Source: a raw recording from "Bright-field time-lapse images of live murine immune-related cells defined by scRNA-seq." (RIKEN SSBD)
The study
Single live mouse cells were filmed, then isolated by an automated cell picker and profiled by single-cell RNA sequencing, which gave each cell its type. One set covers three cell lines (T cell, leukemia, hematopoietic progenitor), apparently imaged as a mixture (inferred from the file name); another covers primary blood cells.

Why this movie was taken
It is one of many recordings pairing a live cell's appearance with its sequencing-defined type; it was not chosen for any event. This cell was assigned to the hematopoietic progenitor line. No treatment or stimulus is recorded; medium, temperature and substrate are unknown. Greyscale bright field, 20x objective, one focal plane, no fluorescent marker: brightness is optical contrast and depends on focus. 30 frames, 1 min apart, 0 to 29 min. The field is 32 x 32 µm (0.08 µm per pixel as shown, enlarged 4x from 0.32 µm pixels, so fine detail is limited), with fixed contrast and no frames dropped or averaged. The crop appears re-centred on the cell in each frame (inferred), so travel cannot be measured, and neighbours or debris may shift because the crop moves.

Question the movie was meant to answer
What do the outline, surface and internal texture of this cell look like over 29 min, and do they change?

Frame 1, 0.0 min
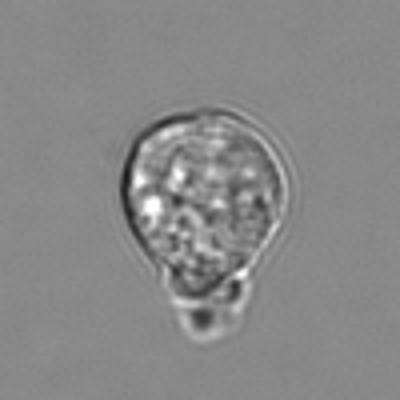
This is a single mouse hematopoietic progenitor-line cell, a type that usually grows loosely attached or in suspension. A thin actomyosin cortex beneath its plasma membrane sets its shape: even tension rounds the cell up, while local differences in contraction or membrane attachment let it polarise, extend protrusions or bleb. Inside, a large nucleus typically leaves limited room for cytoplasm packed with mitochondria, vesicles and granules. With no stimulus recorded, the movie probes how far this cell remodels its outline and contents unprompted, before sequencing gives its identity.

The cell is already asymmetric. Its body, about 13 µm wide, has a smooth, rounded end and tapers at the other into a narrow neck, where two or three paler lobes project some 3–4 µm beyond the granular cytoplasm. Their clear contents suggest that few organelles enter them, as in blebs or a uropod, the contractile rear of a migrating leukocyte; attached membrane fragments are also possible, and one frame cannot decide. The intact edge and dense, varied texture argue against a lysed cell. The refractile spots near one flank are probably granules, vesicles or lipid droplets, and no nuclear boundary can be identified with confidence.

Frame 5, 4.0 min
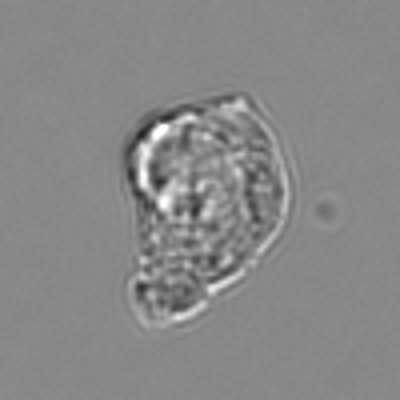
The cell is actively reshaping its cortex while keeping one polarised end, so its asymmetry is not a passive, fixed shape. Within the first minute a single rounded knob replaces the pale lobes, and the whole tapered outline swings by roughly 45°. The interior gives no matching turn, so either the cell pivoted or its pole moved round the body. By 2 min granular cytoplasm fills this pole and is continuous with the body. At 3 min a dark line sets the knob off sharply, and by 4 min granular cytoplasm runs through again; the neck stays about 5–6 µm wide meanwhile. That makes detached membrane fragments unlikely as the main explanation and weakens the earlier idea that few organelles enter this pole.

The opposite side changes just as quickly: a small bulge appears at 1 min, irregular lobes by 2 min and a pointed corner by 4 min. Turnover within a minute fits blebs or actin-driven ruffles, while myosin contraction probably maintains the neck, much as in a leukocyte uropod. Travel direction remains unknown. A curved internal boundary at 3–4 min may be the nuclear edge, but the bright crescent along one flank could equally be a membrane fold.

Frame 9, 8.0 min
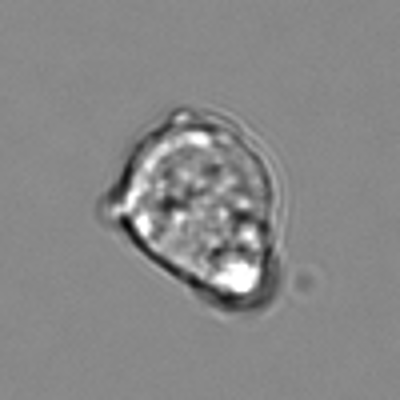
The cell gradually compacts, then its tapered axis swings abruptly. From 4 to 7 min the body rounds up while the granular knob stays joined to it through a neck and shrinks. The cell shortens from about 19 to 16–17 µm, consistent with cortical contraction drawing the knob's cytoplasm back into the body. Between 7 and 8 min the knob and neck disappear. The cell is now a teardrop still about 16 µm long, with a tapered blunt end, a smooth, taut edge beside it and a small pointed tip on the flank. Its outline matches that of a minute earlier turned by roughly 40°, and the refractile pole and a small flank nub both shift in that sense. A pivot that carried the old pole round as its neck filled in is therefore likelier than a new pole, although the granular interior shows no clear matching turn.

Small surface knobs appear at different places at 5, 6 and 8 min, which fits brief local blebbing. The rim thickens and the blunt end becomes very bright while the nearby particle looks unchanged, so the cell has probably become taller or partly lifted, and organelles need not have gathered there. A curved internal boundary at 6 min modestly supports a large nucleus.

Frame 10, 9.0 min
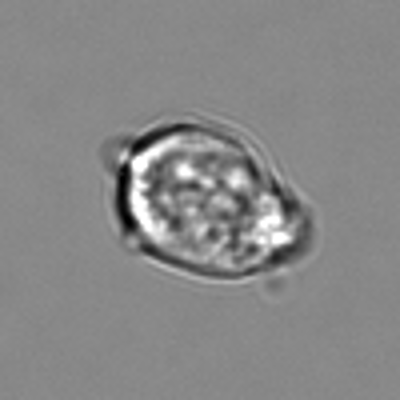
The whole cell probably pivots by roughly 30–50° while its cortex keeps remodelling. The blunt pole, the flank tip and the small surface knob all shift around the body in the same sense as the swing a minute earlier, and the nearby particle does not follow them. Carrying existing landmarks round is simpler than building each anew, although the granular interior shows no clear matching turn. A weakly attached cell could turn this way through uneven cortical pulling or fluid drift.

Real shape change accompanies the turn. The straight, taut edge bows outward, making the body a more regular oval still about 16 µm long. The pointed tip withdraws to a small nub, while the former knob, if it is the same one, widens into a faint, blurred bulge, as an expanding bleb would; it lies out of focus, so its contents cannot be judged. The blunt pole narrows into a shouldered cap, and its glare now resolves into several refractile spots, so some granules or vesicles may sit there after all, although tilt could also reveal them.

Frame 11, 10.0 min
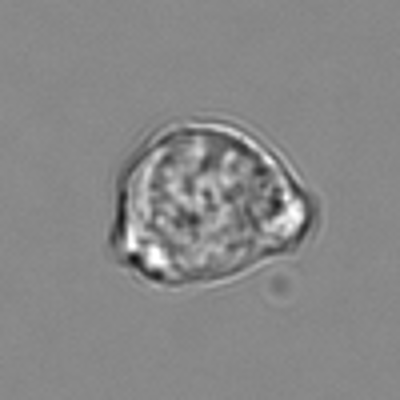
The cell now broadens without turning much. Its blunt pole and the old nub site keep nearly the same bearings, so local cortical remodelling explains this minute better than another pivot. The body widens to about 12–13 µm across while staying about 16 µm long. Its heavy rim thins and its texture becomes finer and more even, as if the cell had flattened; the nearby particle looks as it did at 8 min, which makes a focal-plane shift less likely.

The blurred bulge is gone within the minute, consistent with a bleb drawn back as actin and myosin reassemble beneath its membrane. Near the former nub, the cell forms a low, angular corner with a refractile spot just inside, perhaps a small protrusion or membrane fold. The blunt pole shortens, with an inward-curving edge beside it, so contraction there probably persists. A curved internal line sets off a paler crescent along the side opposite this pole; it could mark the nuclear edge or the limit of granule-rich cytoplasm.

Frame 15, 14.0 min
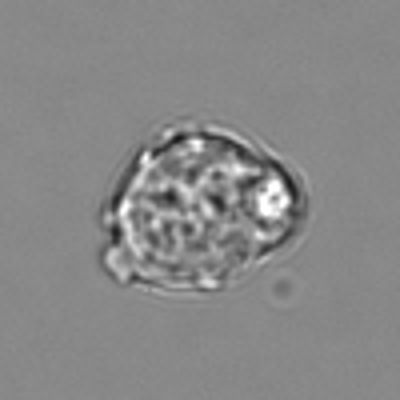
The cell now holds one polarised axis while its cortex remodels mainly on the opposite side. The blunt pole keeps nearly the same bearing throughout, and a refractile cluster persists there despite changes in contrast. That strengthens the case for gathered vesicles, granules or a small vacuole, which I had first put down to thickness or focus. By 14 min the pole is broader and the inward curve beside it has eased, so local contraction has probably relaxed.

Opposite the pole, a knob at 11 min gives way to a smooth, rounded edge at 12 min, then to straight facets and corners at 13 min. These facets probably reflect uneven cortical tension or attachment. By 14 min the outline has rounded again, with several tiny knobs and a pale, roughly 2–3 µm bulge, consistent with blebs where membrane detaches from cortex. Blebbing can accompany cell death, but the body shows no clear shrinkage and earlier knobs withdrew. Bright internal patches at 12 min vanish within a minute, so a height or focus change is likelier than lasting organelle rearrangement.

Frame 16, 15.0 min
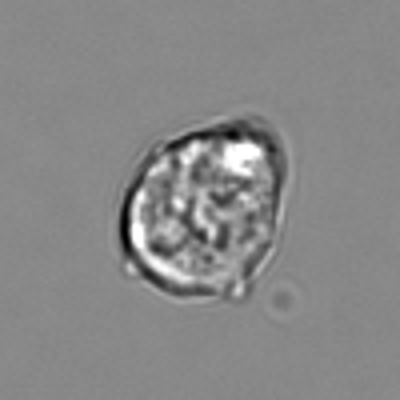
The cell's polarised axis swings again, carrying its refractile cluster with it. The cluster and the blunt pole move together through about 45–50°, and small knobs on the opposite and lower flanks shift the same way by about 25–30°, while the nearby particle barely moves. A pivot would explain the outline, but the rest of the granular interior does not clearly turn, so some of the change is probably the pole moving round the body. Because the cluster stays with the pole, the case for gathered vesicles or granules remains. Its spots now merge into one bright patch, but tilt could do that without any change in content.

The cortex also tightens. The long axis shortens to about 15 µm, the large pale bulge is lost from its former place, and the edge opposite the pole becomes a smooth arc, as myosin contraction and bleb retraction would produce. The heavier rim and inner bright crescent suit a taller cell; the nearby particle looks unchanged, so a focal-plane shift is less likely. One small knob beside a straight facet may be the bulge's remnant or a new bleb.

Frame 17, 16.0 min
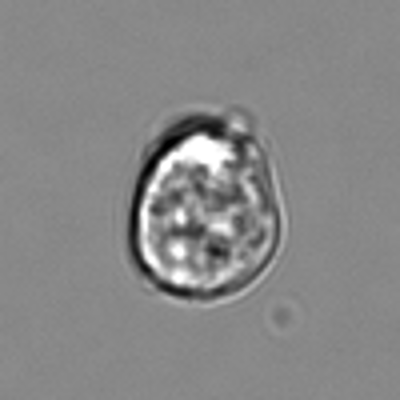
The progenitor rounds into a smoother egg shape while its refractile pole moves further round. The patch and the narrower end lie about 30–40° on, in the same sense as before, and the granular interior turns by a similar angle, so a pivot is better supported than a minute ago. The surface knobs do not simply follow: the one opposite the pole and a smaller one elsewhere vanish, and a new knob, about 2 µm across, stands beside the refractile pole. Bleb withdrawal and fresh blebbing fit best, although rolling out of the focal plane could hide some knobs and reveal others.

The straight facet gives way to a continuous curve, and the cell measures roughly 15 by 12 µm, suggesting that cortical tension has become more even away from the pole. The refractile patch spreads beneath the pole, and the rim thickens along one flank. Tilt or extra thickness explains both more simply than granules gathering within a minute. The intact edge and varied texture still argue against lysis.

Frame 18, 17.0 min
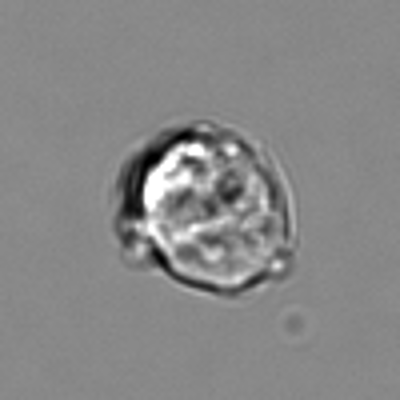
The progenitor loses its tapered pole and rounds up, while blebbing spreads to several separate sites. Its body changes from about 15 by 12 µm to roughly 14 µm in both directions, so it becomes less elongated without obvious shrinkage. Local contraction at the old pole has probably relaxed.

A lobed cluster about 3 µm across and a smaller knob with a refractile spot now project from opposite flanks. Flat facets and a corner lie between them, suggesting uneven cortical tension. The knob beside the former pole is reduced to a tiny bump, or has been replaced by one. Growth and withdrawal within a minute fit blebs, though folds rolling into focus could contribute.

The refractile patch breaks into a crescent about 50° round the flank, but the possible knob remnant shifts only about 20°, so a rigid pivot alone does not explain this minute. Because the patch again lies against the thickest rim, local thickness or tilt may explain more of it than gathered granules do. The intact edge still argues against lysis.

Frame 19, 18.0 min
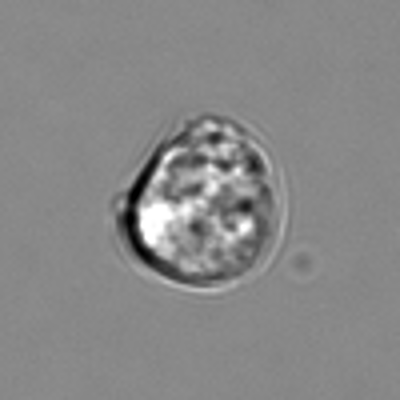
The progenitor becomes polarised again, while most of its surface knobs are drawn in or roll out of focus. A narrow, blunt cap now rises where only a tiny bump stood a minute ago. Refractile and dark spots fill it, so granular cytoplasm probably flowed in, unlike in a pale, organelle-poor bleb. A taut, straight flank beside the cap and a smooth arc opposite suggest uneven contraction near the cap and even tension elsewhere. The cell narrows to about 12 µm but stays nearly 14 µm long, without clear evidence of volume loss.

The lobed cluster shrinks to one faint bump and the knob on the other flank disappears, as expected for reversible blebbing. The refractile patch shifts a further 50–65° round the flank, still against the thickest rim, but the faint bump does not follow, so a simple pivot is unsupported. The patch now lies well away from the new pole, so it does not mark the polarised end; local thickness or tilt explains it better than gathered granules.

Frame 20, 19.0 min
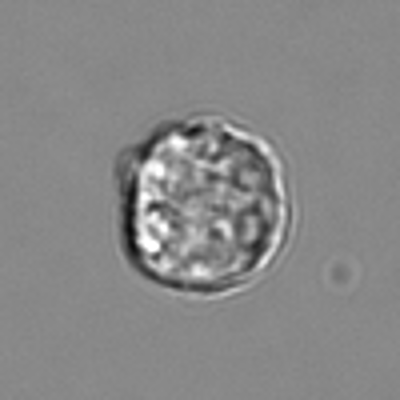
The progenitor loses its new pole within a minute and rounds up, so this polarity is short-lived. The granular cap sinks into a broad shoulder, leaving only a low, uneven edge, and the taut flank beside it bows outward. The body widens from about 12 to 13 µm while staying about 14 µm long, as expected if contraction around the cap relaxes and its cytoplasm merges back into the body.

On that same flank, where only a faint bump stood, the cell now carries a faint, blurred low bulge roughly 3 µm along the edge. It could be a bleb, either grown from the bump or newly formed closer to the old cap, but it lies out of focus and its contents cannot be judged.

The refractile patch breaks into separate spots strung along the flank without swinging round the body, so there is little sign of a pivot. Individual granules or vesicles may therefore contribute after all, alongside local thickness. Rounded, vesicle-like profiles appear near the opposite flank, but the thinner rim and finer texture suggest that a change in the cell's height helped reveal them.

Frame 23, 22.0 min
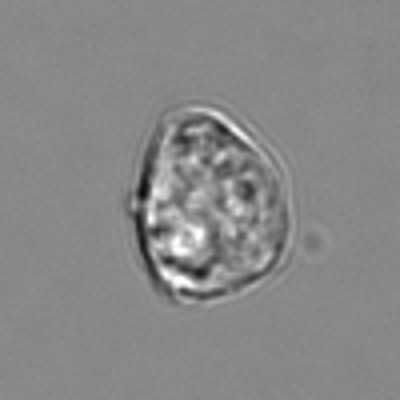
The progenitor elongates again and moves its narrow end to the opposite side, apparently by remodelling its cortex rather than turning. From about 14 by 13 µm, it lengthens to roughly 15–16 by 12 µm by 20 min, tapering toward one end; by 21 min that end is rounded and the opposite one narrows. A small knob on the flank between them, perhaps the remnant of the low bulge, stays within about 25° of the same bearing. The long axis only rocks by about 30° and back, which argues against a half-turn. Contraction probably relaxed at one end and strengthened at the other; the straight flanks meeting at the narrow end at 22 min fit uneven tension.

Blebbing remains brief and local: an angular bulge with a refractile spot at 20 min is lost, and a separate knob, about 2–3 µm across, is present only at 21 min.

Near the broad end, a bright, ring-like patch bordered by a dark curved band stands out at 22 min. Refractile clusters lay on the same side of the cell at 19–21 min, so it may continue them, as a vacuole or gathered vesicles; a membrane fold or tilted nuclear edge is also possible. The intact outline still shows no lysis.

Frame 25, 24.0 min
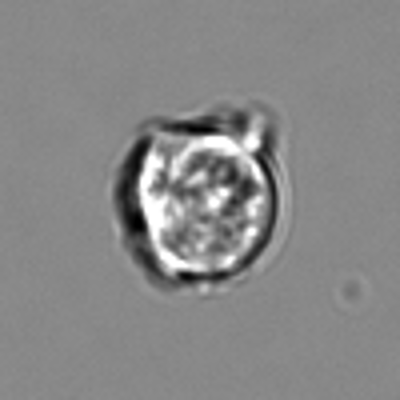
The progenitor first sharpens its angular shape, then abruptly rounds up. At 23 min it is still about 16 by 12–13 µm, with straighter flanks, an uneven, lobed broad end and a new corner holding a refractile spot. Within the next minute the narrow end is drawn in and the body becomes about 13–14 µm across. Rising, more even cortical tension, perhaps with loosened attachment, would explain this. The heavy rim and bright inner band suit a taller cell; the nearby particle looks as it did at 22 min, so a focal-plane shift is less likely.

Cortical remodelling stays uneven: a knob about 3 µm across with a refractile spot projects near the former corner, probably formed from it as a bleb or fold, while the opposite flank stays flattened and the earlier flank knob is gone.

The ring-like patch persists at 23 min without its dark band, modestly favouring a vacuole, but cannot be identified at 24 min. A bright arc now encloses a rounded interior; it could be the nuclear edge or the thick body's optical border.

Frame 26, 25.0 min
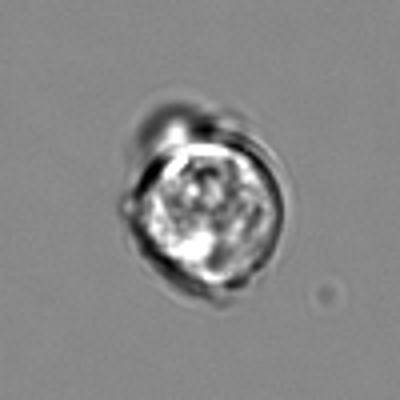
The progenitor probably pivots by about 45–55° without losing its uneven cortex, as a weakly attached cell could under lopsided cortical pulling or fluid drift. The large knob, the angular corner and flattened flank across from it, and the short facet between knob and corner all move round in the same sense and keep their order. The granular interior turns with them by about 50°, while the nearby particle does not swing. Surface and contents turning together support a pivot better than at any earlier step, and fit the loosened attachment suggested at 24 min.

Local remodelling continues: the knob spreads into a blurred dome about 4–5 µm wide, as an expanding bleb would, though part of it may lie out of focus. A tiny knob now sits at the former corner. The body stays about 12–13 µm across, with no clear shrinkage.

A compact refractile patch replaces the long bright band along the flattened flank, from gathered vesicles or tilt. The bright arc now follows the cell's edge more closely, modestly favouring an optical border over a nuclear edge.

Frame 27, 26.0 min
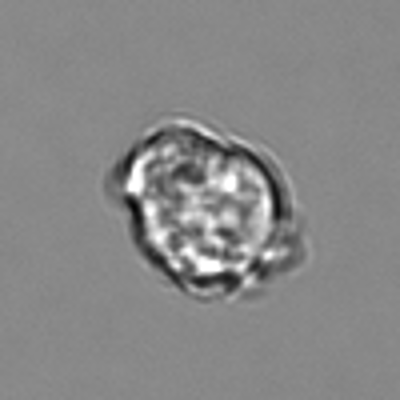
The progenitor loses its dome and gains a broad, granule-filled shoulder while a lobe appears nearly opposite. The shoulder is about 9 µm wide, sharply bounded and filled with texture continuous with the body. Either the dome merged into the body as the constriction at its base relaxed and cytoplasm flowed in, or the cell turned on again: the outline matches that of a minute earlier turned by about 40°, and a small blurred cap over a refractile spot now stands on the flank where such a turn would carry the dome. The granular interior shows no matching turn, so this step cannot be settled. The bright arc beneath the dome disappears with that boundary, further favouring an optical edge over a nuclear one.

Shallow notches flank the shoulder, so cortical contraction probably persists there. The new lobe projects about 3–4 µm and contains refractile spots. It lies on the side where the nearby particle was, and that particle is no longer visible separately, so at least part of the lobe is probably overlapping debris. The body broadens to roughly 15 by 13 µm without losing its rim or varied texture, arguing against collapse or lysis.

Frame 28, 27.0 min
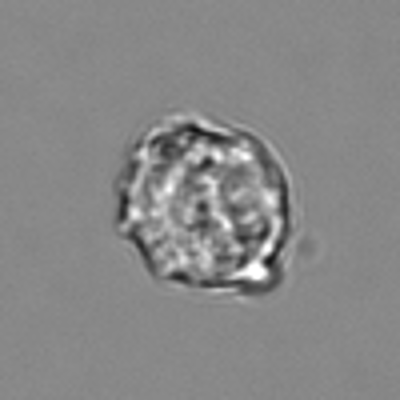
The progenitor rounds up again by smoothing its broad shoulder into the body, leaving it roughly 14 µm across in both directions. The shallow notches beside the shoulder become a small pointed tip and a low corner, while a straight facet persists below the tip. Contraction there has probably eased without the cortex becoming fully even. Beneath the former shoulder, the faint, doubled edge suggests a thin fold or ruffle.

The 3–4 µm lobe is gone, and the nearby particle reappears almost where the lobe's outer part lay, so that lobe probably included overlapping debris. A blunt knob about 2 µm long now stands closer to the cell's facetted side, with an intensely refractile patch at its base. It could be the lobe's remnant or a new bleb. The notches shift about 20° one way while the lobe's site and the knob lie the other way, and the outline as a whole does not turn, so cortical remodelling explains this minute better than a pivot.

Finer internal texture and a thinner rim suggest that the cell has flattened; the intact edge still argues against lysis.

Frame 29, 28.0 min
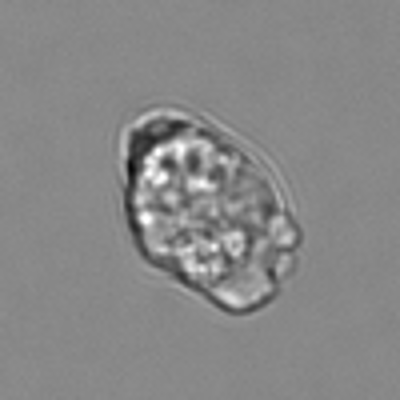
The progenitor abruptly polarises and pushes out a pale, lobed end where the blunt knob stood. From about 14 µm across it stretches to roughly 18 by 11-12 µm, with a smooth, narrower end opposite. The main lobe, about 4-5 µm wide, is nearly free of granules, so the cytoplasm entering it probably excludes organelles. An actin-rich pseudopod would do this through its dense meshwork, while a pressure-driven bleb could fill before granules follow. The knob's bearing suggests this end grew from it, but travel direction is unknown.

Two smaller lobes separated by a cleft suggest uneven membrane-cortex attachment, although the fainter one may overlap the nearby particle, no longer separately visible. The pointed tip and low corner smooth away.

The intense patch at the knob's base vanishes, favouring a fold or optical effect over lasting granule clustering. Distinct vesicle-like profiles, including a ring about 2 µm wide, now fill the body, though focus may have revealed them.

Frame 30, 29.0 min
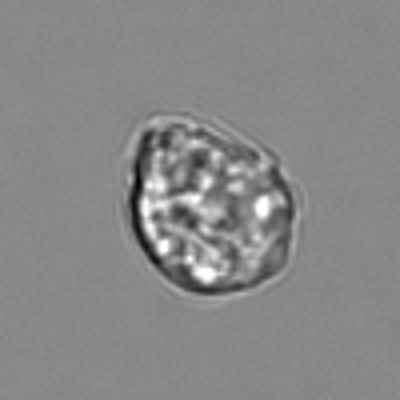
The progenitor draws its lobed end back into the body within a minute, so this polarity is as brief as the granular cap at 18 min and much briefer than the necked pole of the first 7 min. The cell shortens from about 18 to 15–16 µm and broadens to about 13 µm, with a smooth arc replacing the lobes and cleft. A granule-poor pocket roughly 2–3 µm wide remains beneath the membrane, bounded inward by a pale line. It is probably the remnant of the clear lobe, and granular cytoplasm has not refilled it. Withdrawal this fast fits bleb retraction by reassembled actomyosin, but a collapsing pseudopod could look the same.

The opposite end becomes more angular beside a straight flank, so cortical tension is still uneven. The ring-like profile cannot be followed, while compact refractile spots and thin internal lines appear. Vesicles, folds or a focus change could explain these, and the nucleus remains unidentified.

Over 29 min, then, the cell repeatedly polarises, blebs and rounds up, with no permanent axis, sustained shrinkage or visible lysis.

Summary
This progenitor's shape is probably set by a contractile actomyosin cortex pulling on a soft, granule-filled body: uneven tension polarises the cell, even tension rounds it, and local membrane detachment makes blebs. No marker shows these molecules, so the mechanism is inferred from shape and speed. At 0 min the cell has a rounded body, a narrow neck and pale terminal lobes. The outline swings by about 45° in the first minute, granular cytoplasm fills the pole by 2 min, and this necked pole lasts to 7 min, the longest-held polarity. The neck is lost at 8 min as the axis swings, probably carrying the old pole round; a blunt pole then keeps nearly the same bearing from 10 to 14 min, swings further at 15–16 min and is lost by 17 min. The cell forms a granular cap at 18 min, loses it at 19 min, elongates at 20–23 min and rounds again at 24 min. It pivots with a large dome at 25 min, extends a clear lobed end at 28 min and withdraws it at 29 min. Small knobs come and go throughout, without sustained shrinkage or visible lysis.

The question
The movie answers this clearly for the outline, and partly for the surface and interior. The outline changes repeatedly, from necked (0 min) to angular oval (10 min), capped egg (18 min), rounded with a dome (25 min), lobed and elongated (28 min) and compact again (29 min). The surface alternates between smooth arcs, flat facets and brief knobs, most clearly at 17, 24–25 and 28–29 min, though some may roll in or out of focus. The interior stays densely granular, but its bright patches shift with height and tilt, so organelle movement is unproven and the nucleus unidentified. One-minute sampling leaves protrusion dynamics unresolved. Re-centring hides travel, but the nearby particle stays within about 15 µm of the cell from 3 to 27 min; if it is fixed, the cell wanders by several micrometres a minute without sustained migration.

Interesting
1. The cell makes both granule-filled and granule-poor protrusions (18 versus 28 min), and a clear pocket remains after retraction (29 min). In other cells, blebs grow within tens of seconds as actin-free cytoplasm flows in, and a rebuilt cortex can retract them [PMC9337749]. Blebs and actin-rich pseudopods may coexist, or these may be stages of one process. Confidence is moderate for the contrast, low for mechanism. Imaging F-actin, membrane and organelles every few seconds, with myosin or Arp2/3 inhibited, would test this.

2. Several outline swings of about 30–50° share one sense (7–9, 14–16 and 24–25 min) and coincide with a heavy rim, while the nearby particle's contrast stays constant. The cell may rise, loosen its attachment and pivot, then flatten and hold its bearing. Confidence is high for a whole-cell pivot at 24–25 min, where the interior turns too, moderate at 15–16 min, lower at 7–9 and 14–15 min, where mainly the outline turns, and low for cause. Uncropped three-dimensional imaging with tracer beads on adhesive and non-adhesive surfaces would test this.

3. Polarity lasts several minutes early on but only a minute or so at 18 and 28 min, yet the cell keeps remodelling. Cultured human CD34-positive progenitors can polarise [PMC2794375], and another cell of this mouse line keeps a stalked knob for its whole 29 min, while a third loses its pole within about 5 min; a T-line cell stays round. The cortex may switch between tension states, or be stressed by handling. Confidence is high for the shape changes, low for a switch. Longer, faster movies of many cells with myosin and viability reporters would test this.

